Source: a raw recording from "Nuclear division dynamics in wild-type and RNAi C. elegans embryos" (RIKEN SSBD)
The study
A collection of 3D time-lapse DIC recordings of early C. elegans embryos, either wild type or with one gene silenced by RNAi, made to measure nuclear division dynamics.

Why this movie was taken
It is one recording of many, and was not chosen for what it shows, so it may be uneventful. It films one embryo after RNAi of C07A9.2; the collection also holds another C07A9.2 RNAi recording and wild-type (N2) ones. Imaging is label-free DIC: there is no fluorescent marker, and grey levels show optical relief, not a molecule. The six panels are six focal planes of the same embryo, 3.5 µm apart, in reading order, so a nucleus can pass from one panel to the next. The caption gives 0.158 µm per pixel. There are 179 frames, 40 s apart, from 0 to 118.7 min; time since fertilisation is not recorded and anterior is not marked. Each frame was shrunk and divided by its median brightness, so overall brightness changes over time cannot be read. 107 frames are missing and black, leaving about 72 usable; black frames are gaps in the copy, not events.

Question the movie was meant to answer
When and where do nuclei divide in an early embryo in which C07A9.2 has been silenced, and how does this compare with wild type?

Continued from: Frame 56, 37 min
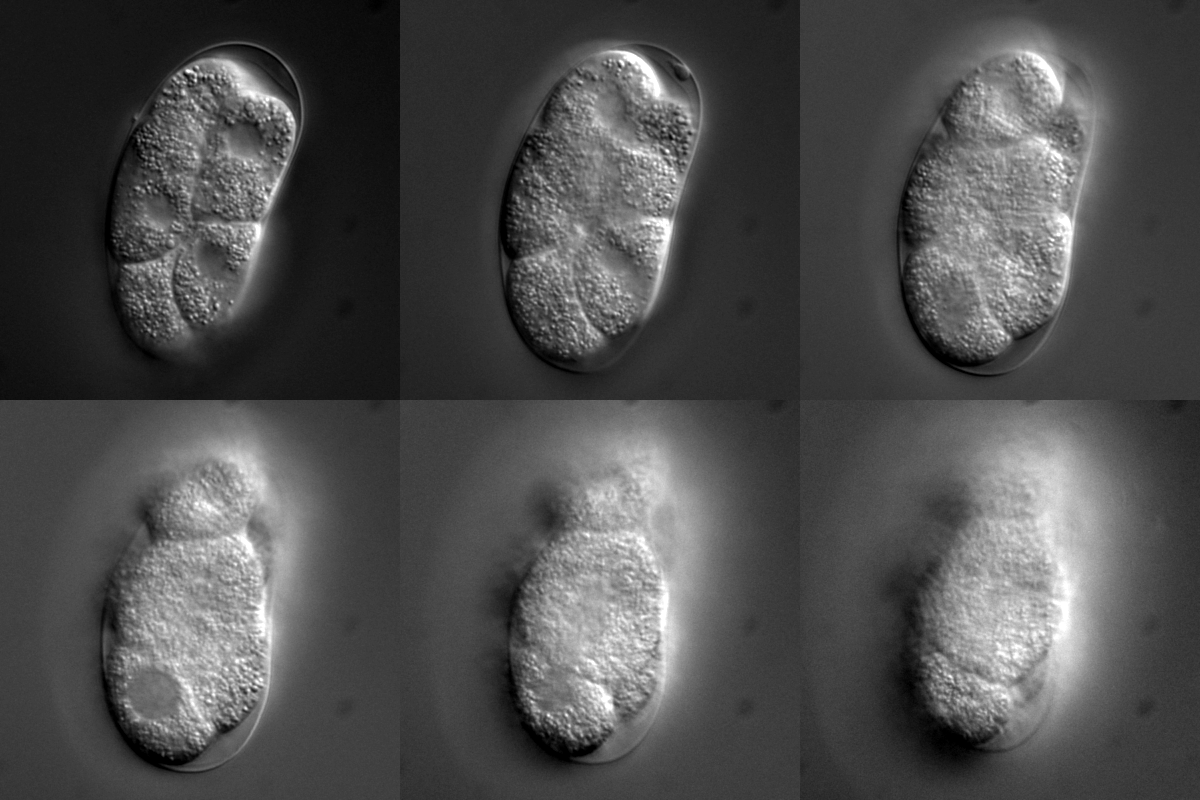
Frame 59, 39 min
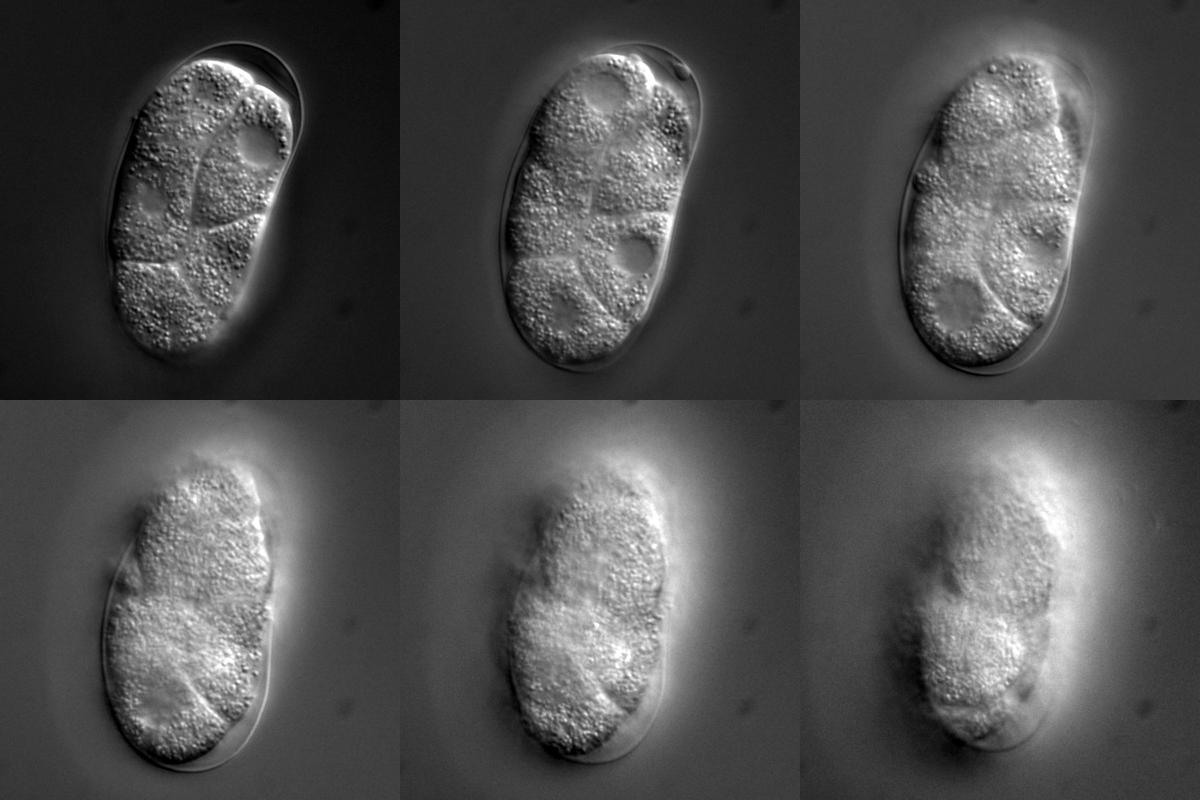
EMS is dividing along the anterior-posterior axis while P2 still has a nucleus, which supports the earlier reading that EMS entered mitosis first. EMS stretched forward by 38 min, and by 39 min a notch in the deepest planes separates an anterior lobe, the future MS, from a posterior one next to P2, the future E. The ABa daughter that occupied the deep anterior has risen, its nucleus moving from the third plane to the second, so the anterior lobe is unlikely to be that cell. Complete membrane closure is not clear. In wild type, P2's Wnt and MES-1/SRC-1 signals orient this spindle; the axis here is consistent with that.

P2's nucleus has risen from the fourth plane to the third, while the posterior ABp daughter's has sunk from the first into the second and third. These opposite shifts rule out simple focus drift; EMS elongation inside the eggshell probably displaced its neighbours. The AB daughters' nuclei have become larger and rounder, showing interphase reassembly.

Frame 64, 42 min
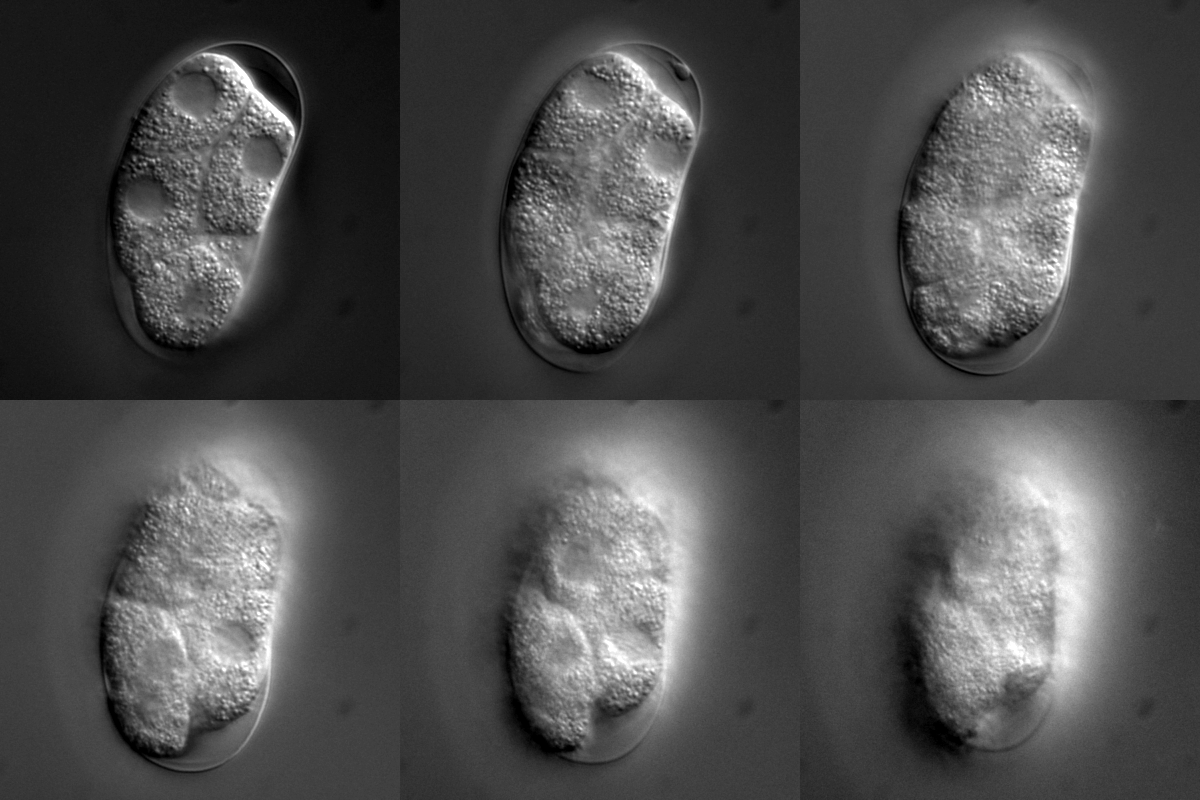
EMS has finished cleaving and P2 has probably divided as well, which would take the embryo to eight cells. A sharp membrane separates the deep anterior cell, MS, from a long cell on one posterior flank, probably E. Both hold re-forming nuclei in the fourth or fifth plane, as sisters should.

Above them, a rounded posterior cell has withdrawn from the shell and carries the smallest nucleus, about 4 µm across against roughly 6 µm in the AB cells. I read it as C, newly born from P2, because P2's full-sized nucleus was still visible at 39 min and a partition in the third plane now marks off a small posterior cell, probably P3. Cleavage itself fell in the gap. In a wild-type recording P2 also cleaves about three minutes after EMS.

The cells have changed depth. The posterior ABp daughter's large nucleus sank from the second and third planes to the fourth and fifth, while the most anterior AB nucleus rose. These opposite shifts suggest further rolling about the long axis, with E swinging up onto a flank and C facing up, where a dorsal view should show it. Packing forces inside the eggshell probably drive this. The four AB nuclei remain in interphase or early prophase.

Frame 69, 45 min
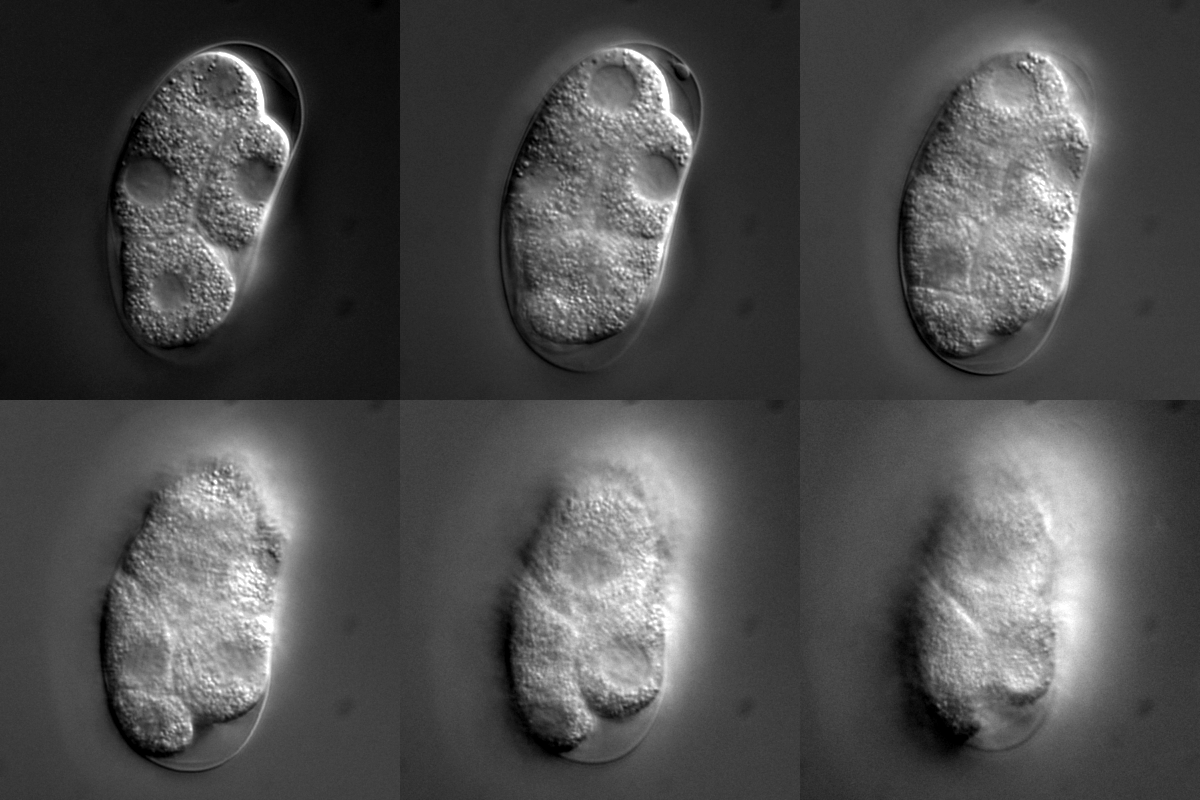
P2's unequal division is now clear: C lies uppermost at the posterior and a small, rounded P3 sits at the pole beside E, so the embryo has eight cells. The partition around P3 sharpened by 43 min, and by 45 min P3 shows a faint clearing in the fourth plane. C's nucleus has grown from about 4 to 5 µm and stays behind the older nuclei, as expected of the youngest sister pair. In wild type, PAR-based polarity makes this division unequal and sends germline factors mainly into P3. P2 follows EMS by a few minutes, so lineage order remains normal after C07A9.2 RNAi.

E's nucleus has enlarged to about 7 µm in the third and fourth planes, with MS's deeper and more anterior in the fifth. All four AB nuclei are large and smooth. They include that of the posterior ABp daughter, which is deep on the flank opposite E, and none has broken down yet.

The anterior AB nucleus sank as E's and C's rose, indicating continued cell repacking rather than focus drift.

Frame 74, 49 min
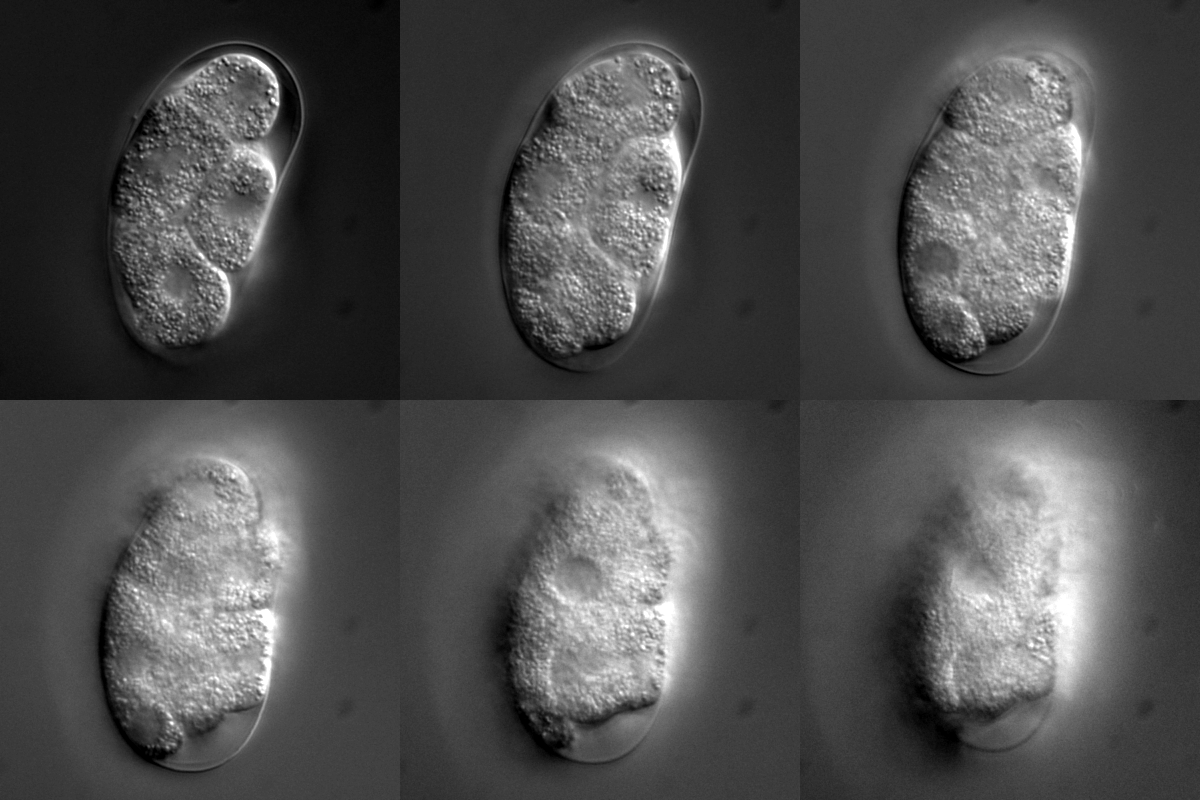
The four AB granddaughters have begun their next mitoses nearly together, while MS, E, C and P3 stay in interphase. At 45 min each AB cell had a large, smooth nucleus. By 49 min the anterior and middle cells had lost those sharp outlines and held only diffuse yolk-poor patches, so their envelopes have broken down. One middle cell has lengthened along the anterior-posterior axis, and granule-poor areas in the anterior cell reach from the top planes to the fourth, suggesting elongation in depth. The deep posterior ABp daughter is furthest along: it has stretched across the embryo in the fifth plane with a clear zone at each end, as in anaphase. No new partition is clear, so I would not yet count new cells.

The previous AB division was seen at about 34 min, giving a roughly 15-minute cycle, close to wild type. The non-AB nuclei have stayed intact: MS's in the fifth plane, E's compact in the third, P3's as a clearing in the fourth, and C's still small in the top plane. Their different clock reflects lineage, since AB cells cycle faster than the descendants of P1. The cleft between P3 and the stretching AB cell has narrowed.

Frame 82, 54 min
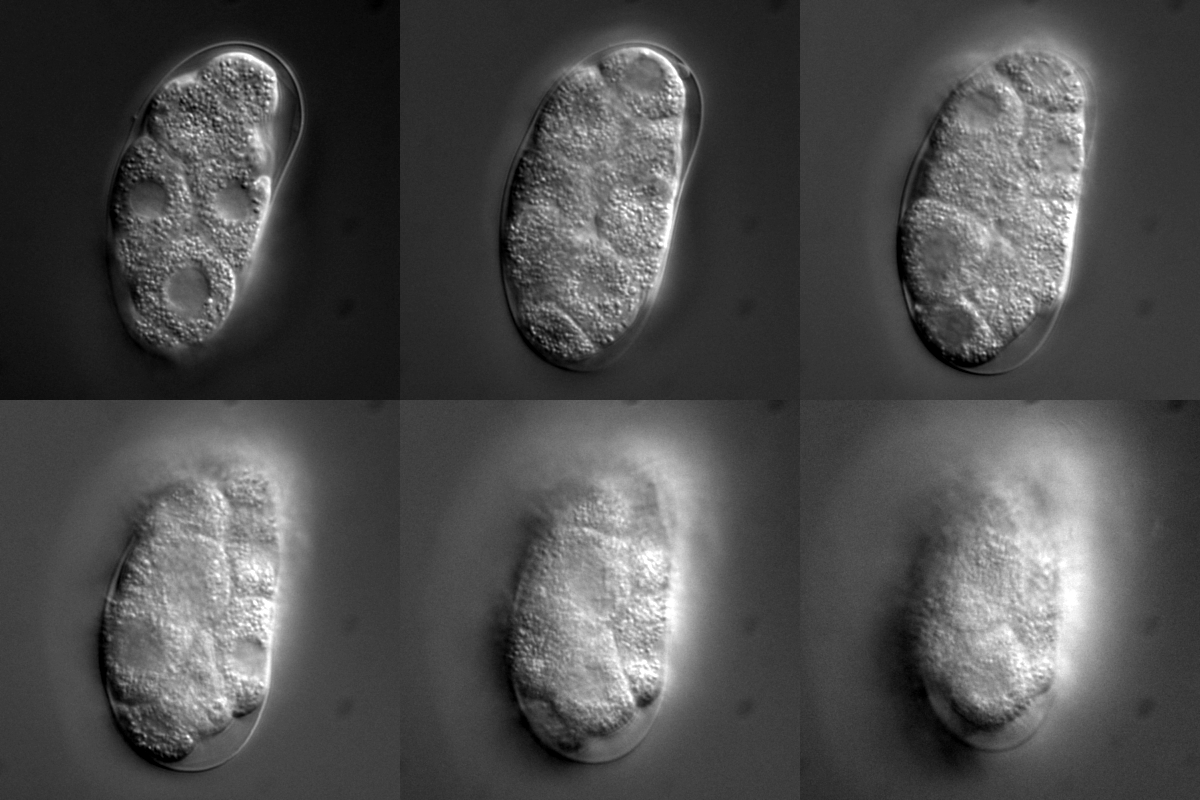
The four AB granddaughters have completed their divisions, and the embryo has reached the 12-cell stage or nearly so: I can trace seven probable AB nuclei, with the eighth unclear. Just after 49 min, new membranes were already separating the anterior pair and splitting the deep posterior AB cell into a narrow flank cell and a rounded posterior one.

By 51 to 52 min small nuclei were visible in the daughters. By 54 min several had become large, smooth discs, showing rapid interphase reassembly without obvious defects.

MS now enters mitosis, with E close behind. MS had a nucleus nearly 9 µm across at 52 min, but by 54 min its deep territory holds only a yolk-poor zone with aligned granules, suggesting envelope breakdown and a spindle. E's nucleus, on one flank in the third and fourth planes, is fading at the same time. C's nucleus in the top plane has kept growing since its birth and is intact, as is P3's. In wild type, MS and E also divide before C and P3. The cells have packed more closely, closing the posterior clefts as mitotic rounding subsided.

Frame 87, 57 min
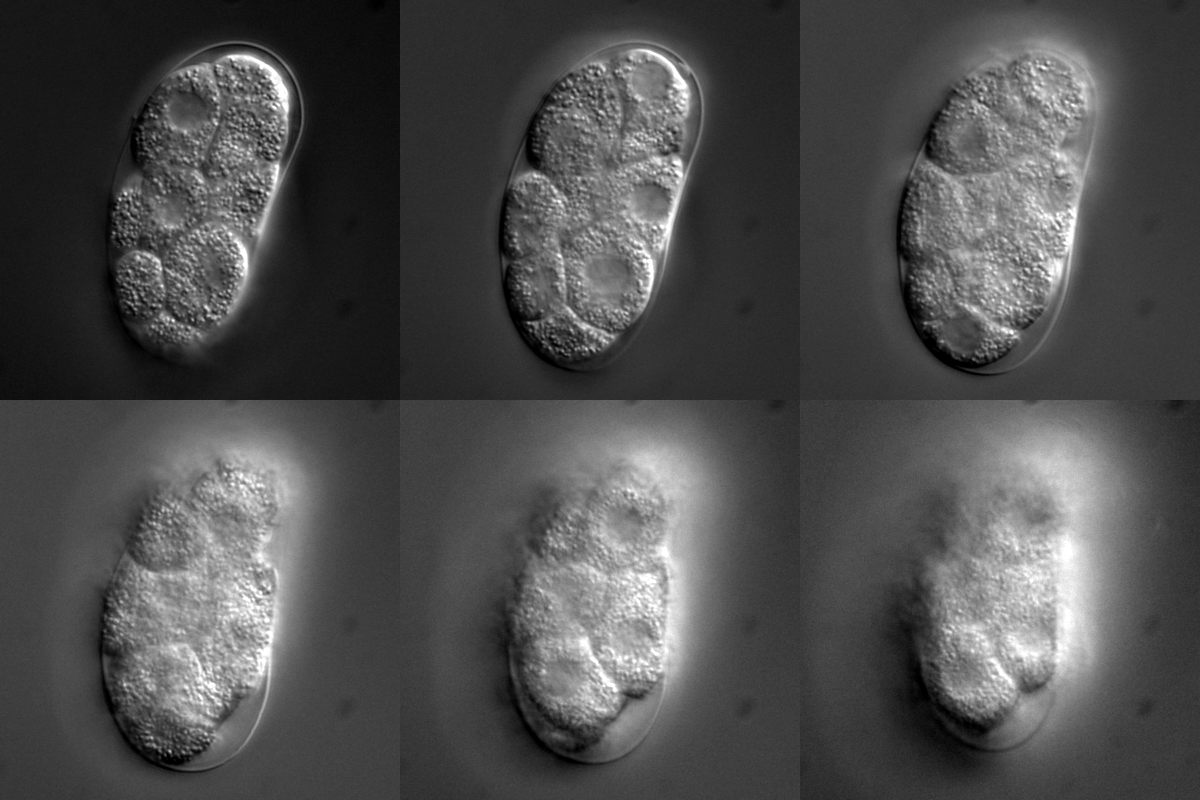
E has divided, about 17 minutes after it was born, while the AB cells stay in interphase. At 55 min its flank territory held only a diffuse yolk-poor zone. By 57 min two narrow cells lie there one behind the other, probably Ea and Ep. A wild-type recording shows a similar interval of about 17 minutes. The middle cytoplasm in the deep planes lacks sharp nuclear outlines, so MS is probably dividing or just divided, though I cannot mark out its daughters.

The embryo has also rolled about its long axis. The E daughters' flank rose from the third and fourth planes to the top two, and an anterior AB nucleus on that side rose from the third plane to the first. On the other side, C's large nucleus and a middle AB nucleus sank from the first plane to the second. These opposite shifts rule out focus drift. Elongating mitotic cells probably push their neighbours around inside the shell, though movement of the whole embryo is also possible.

I can now find eight AB nuclei, including one deep in the anterior and one in the rounded deep posterior cell. C's nucleus, about 9 µm, and P3's near the pole remain intact. Division order still looks normal after C07A9.2 RNAi.

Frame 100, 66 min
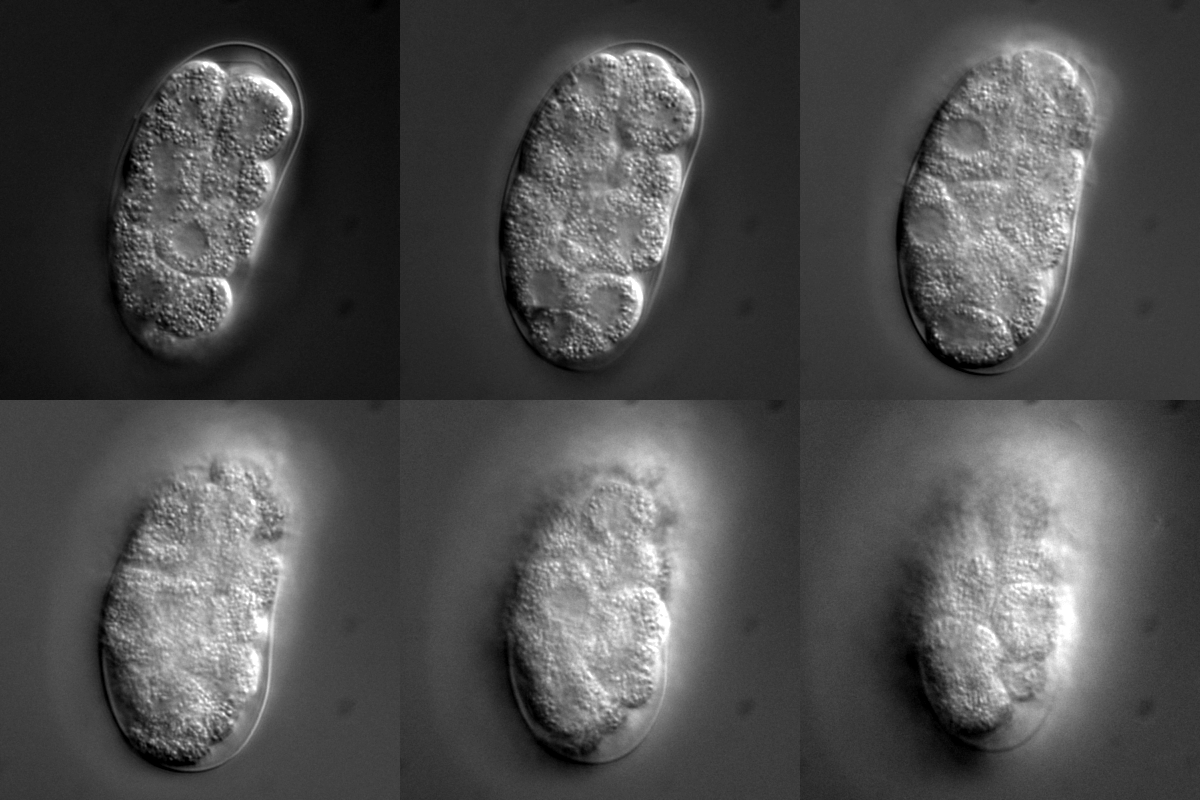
C has divided after MS and E, keeping the wild-type order, and the AB lineage has probably gone through another round as well. By 59 min C's large nucleus had given way to a yolk-poor zone drawn out along the anterior-posterior axis, suggesting a spindle. By 66 min a deep cleft crosses C's former territory, leaving a cell with a re-formed nucleus and a more posterior one that bulges toward the pole, probably Ca and Cp.

Most AB nuclei were intact at 59 min, but at 66 min few are sharp and smaller cells bulge at the anterior, so AB's descendants have probably gone from eight toward sixteen. Cleavage fell in the gap, so sister pairs and an exact count are uncertain. An interval of 10 to 17 minutes since the last AB round fits the roughly 16 minutes in wild-type recordings, with no obvious arrest after C07A9.2 RNAi.

By 59 min both E daughters on the flank had rebuilt compact nuclei about 4 to 5 µm across, and these are still there at 66 min. P3's nucleus, round at 59 min, is now an elongated clearing, so P3 is probably entering mitosis. In wild type it divides late, into D and the germline precursor P4. MS's daughters cannot be assigned confidently.

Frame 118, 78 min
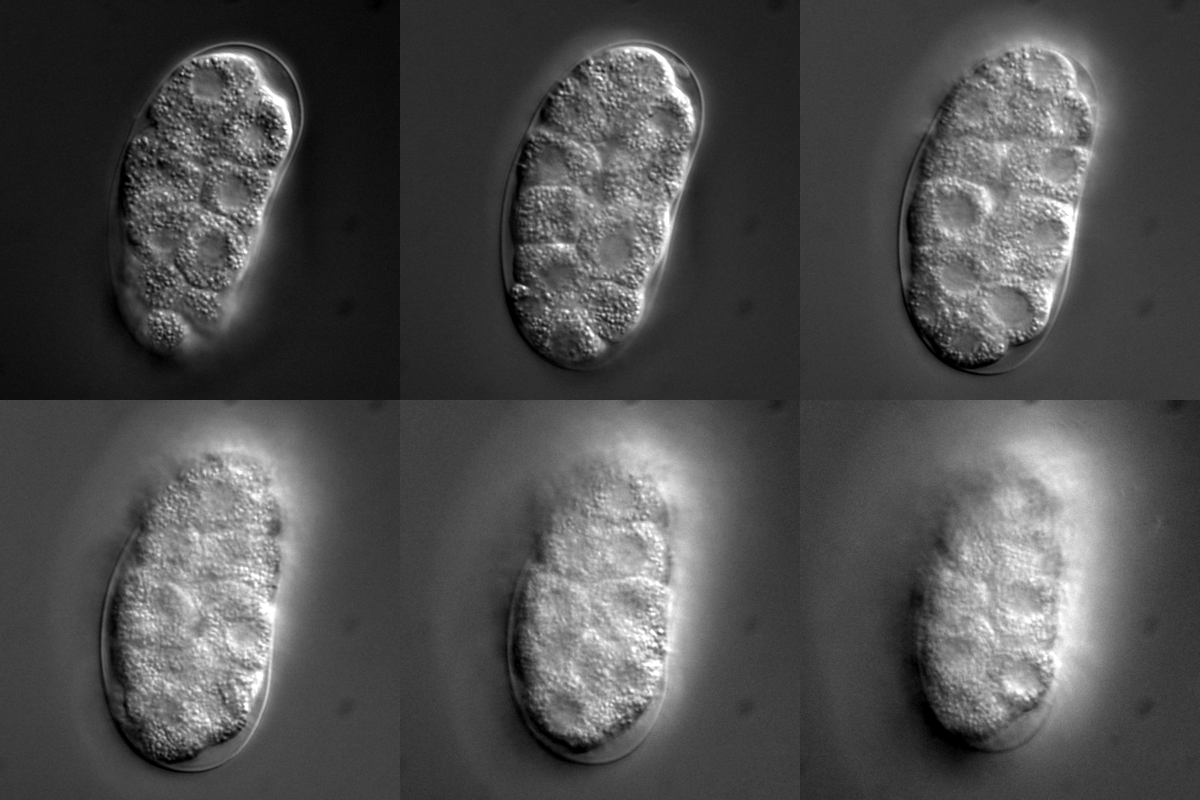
P3 has divided unequally, completing the founder cells, while the AB descendants settle into a longer interphase. At 68 min P3 was drawn into a dumbbell at the posterior pole. By 71 min two cells lie there: a larger one with a clear nucleus, probably D, and a very small one against the flank, probably the germline precursor P4. In wild type the same PAR-based polarity makes each P-cell division unequal.

At 66 to 68 min many AB cells were rounded and few nuclei were sharp. By 72 min smooth, yolk-free nuclei had appeared through the upper three planes, so C07A9.2 RNAi has not blocked reassembly. Three along one flank kept nearly the same positions to 78 min, so these cells have probably not divided again. In wild type this AB cycle averages 28 minutes [PMC4152275], longer than the one before.

The two E daughters have kept their nuclei, and both have started to leave the opposite flank, moving 2 to 4 µm toward the midline by 78 min. This may be the beginning of their ingression. The notched surface has smoothed, and straight borders separate stacked cells. Falling cortical tension probably let adhesion flatten their contacts, with much less rolling than before.

